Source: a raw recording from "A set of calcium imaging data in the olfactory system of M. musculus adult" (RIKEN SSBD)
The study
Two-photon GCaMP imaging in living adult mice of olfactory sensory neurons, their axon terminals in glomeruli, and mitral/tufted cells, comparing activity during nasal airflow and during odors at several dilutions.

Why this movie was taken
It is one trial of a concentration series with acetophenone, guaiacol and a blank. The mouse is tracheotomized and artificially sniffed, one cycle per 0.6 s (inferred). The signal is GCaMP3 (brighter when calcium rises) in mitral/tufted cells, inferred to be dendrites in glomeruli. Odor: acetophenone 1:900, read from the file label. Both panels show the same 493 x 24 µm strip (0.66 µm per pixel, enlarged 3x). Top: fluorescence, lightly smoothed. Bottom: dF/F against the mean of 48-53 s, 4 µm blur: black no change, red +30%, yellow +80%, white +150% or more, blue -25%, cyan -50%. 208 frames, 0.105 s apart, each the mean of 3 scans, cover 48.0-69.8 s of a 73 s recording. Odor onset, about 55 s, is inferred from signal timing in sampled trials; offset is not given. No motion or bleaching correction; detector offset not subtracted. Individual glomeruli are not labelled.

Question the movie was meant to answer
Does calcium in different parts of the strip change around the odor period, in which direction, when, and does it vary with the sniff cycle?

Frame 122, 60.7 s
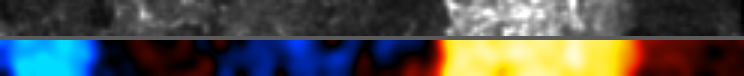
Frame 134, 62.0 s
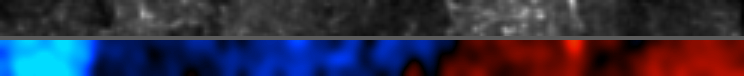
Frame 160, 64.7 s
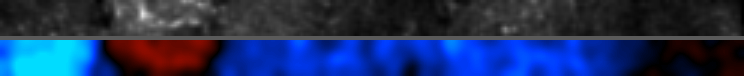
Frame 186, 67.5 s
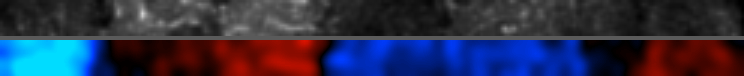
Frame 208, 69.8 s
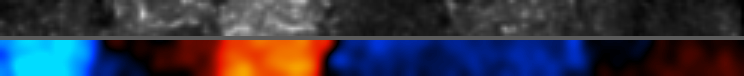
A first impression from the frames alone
Delayed rebound grows sniff by sniff and returns at an earlier sniff phase. Frames: after sitting about 20% low, the middle's successive peaks climb from about -5% near 65.6 s to about 50% by 69.2-69.8 s, several times its pre-odor airflow peaks, with sharp borders. Earlier notes measure peaks about 0.15 s earlier in the sniff than before, while the opposing and far-end regions keep their timing. Simple washout predicts a return to baseline, not a growing overshoot. Inference: sensory neurons may recover with excess excitability, trace odor may pass back through a preferred concentration as it washes out, or silent neighbours may release these cells from inhibition. The trace-odor idea is attractive because the rebound starts sooner after weaker acetophenone, as reported in the notes, and because odor excitation would also advance the phase.

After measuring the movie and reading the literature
Silenced smell cluster rebounds after the odor ends
In one mouse, one of seven measured patches of smell-processing nerve branches fell silent during an odor, then came back stronger than before in both trials with that odor, sooner after the weaker dose and earlier in each sniff; the likely cause, renewed drive from fading odor, was not tested.

The cause could not be tested: there is no nasal odor measurement, no sensory-terminal movie, no weaker acetophenone trial and no repeat. What follows rests on one mouse and one trial per dose. The rebound was seen in 1 of 7 regions, in 2 of 2 acetophenone trials and in 0 of 3 other trials.

Seen. Region B follows the artificial sniff weakly before odor. Acetophenone 1:900 drives it to +147%, then it falls 18-20% below baseline and almost loses its sniff rhythm. From about 65 s each sniff peak exceeds the last, reaching +53%, above anything in the blank after offset correction. B now peaks about 130 ms earlier in the sniff than before odor, while A, D, D2 and E do not shift. At 1:2700 B returns about 2.7 s sooner, peaks at +59%, wanes, and leads by about 100 ms.

Could processing have made it? Injecting the blank's airflow wave onto B's growing rebound gives 11 and 0 ms, an imposed lead is recovered, and model-free peak and rise times agree. Frame shift is 0.1 px or less. Averaging three scans (105 ms) limits precision. The absolute lead depends on the assumed sniff frequency, so it is stated relative to the unshifted regions. The movie stops before the main rebound peaks.

Best reading, inferred (about 65%): sensory neurons feeding B stop transmitting at high odor drive and resume as it falls, so remaining drive excites them. The nearest paper opened, PMC11633753, reports the collapse below baseline, the rebound and its dose-dependent delay in a sensitive glomerulus, and attributes them to depolarizing block. The rebound is thus of a known kind; only its sniff phase was not found in print, and the likely source paper, on phase coding, was not accessible.

Against the reading. B's lead also shrank during the odor, so its later drift does not prove falling odor. D was odor-driven and early, yet shows no rebound or lead in either trial. C returns early (-82, -47 ms) without overshoot. A0 does not recover. After guaiacol 1:100, E stays high but drifts away from its odor phase. Altered excitability of recovering neurons therefore remains a serious rival. Disinhibition is less likely: D switches off at nearly the same time in both trials while B's return differs, and B's modest rise after guaiacol (to +24%) has no lead.

Of the reader's three hypotheses, trace odor with sensory-neuron recovery is favoured, excess excitability is open, and disinhibition is disfavoured. A weaker acetophenone trial (1:8100 or below) would test it: B should stay active through the odor at the early phase.

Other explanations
Altered state of recovering sensory neurons (excess excitability, or lingering intracellular signal) without odor in the nose: about 20%. For: the lead also drifts during the odor, and C is early while below baseline. Against: an overshoot in B that carries the odor-range phase. Lingering receptor current cannot be separated from residual odor here.

Release from lateral inhibition or post-inhibitory rebound: about 10%. Against: D stops at 61.8 and 61.5 s but B returns at 65.4 and 62.6 s; guaiacol suppression then release gives no lead. This contrast is one trial with milder suppression.

Return to a baseline depressed by earlier trials: about 2%. Against: peak exceeds the blank.

Focus, motion, bleaching or averaging: about 3%. Against: shift 0.1 px or less, glomerulus-sharp, absent in the blank.

Phase lead made by growing amplitude or the fit: rejected by injection and model-free timing.

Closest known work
Nearest: PMC11633753 (opened), Sci Adv 2024. In mitral/tufted dendrites of the most ethyl-tiglate-sensitive glomerulus, activity drops below baseline at high dose and rebounds after odor with a delay that grows with strength (Fig. 2H, K captions); the drop is also in sensory terminals; a model explains all three by depolarizing block. Same: shape, compartment, dose-delay. Different: odor, and no sniff-phase analysis in the passages read. Left as new: only the sniff phase of the rebound.

PMC7198493 (opened): sensory neurons lacking OMP silenced by odor and mechanical stimulation through depolarization; no bulb phase.

PMC11908152 (opened): non-monotonic mitral/tufted glomeruli linked to sensitivity, explained by bulb inhibition; no rebound phase in passages read.

PMC6597857 (opened): small transients just after odor under artificial inhalation, attributed to incomplete odorant clearance; no silence then overshoot.

PMC6397952 (opened): cells responding to concentration decrements; single-sniff steps.

PMC3578271 (opened): OFF responses in juxtaglomerular cells; different cells.

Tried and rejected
Growing amplitude as the source of the lead: rejected by injection. 'Elevated calcium always means earlier phase': rejected, since guaiacol 1:100 D stays about +30% yet is slightly late (+21 ms). 'Post-odor phase always equals odor phase': rejected, since guaiacol 1:100 E does not. Phase drift as proof of falling odor: rejected, since it also occurs during odor. Pooled frequency fits (1.66-1.69 Hz) are biased by phase drift, so one frequency was used and unshifted regions served as reference. Gray levels were not compared directly because display contrast looks scaled per movie. A0 sits near the -50% display floor (late amplitude 0.1-0.2%), so its recovery and phase cannot be judged.

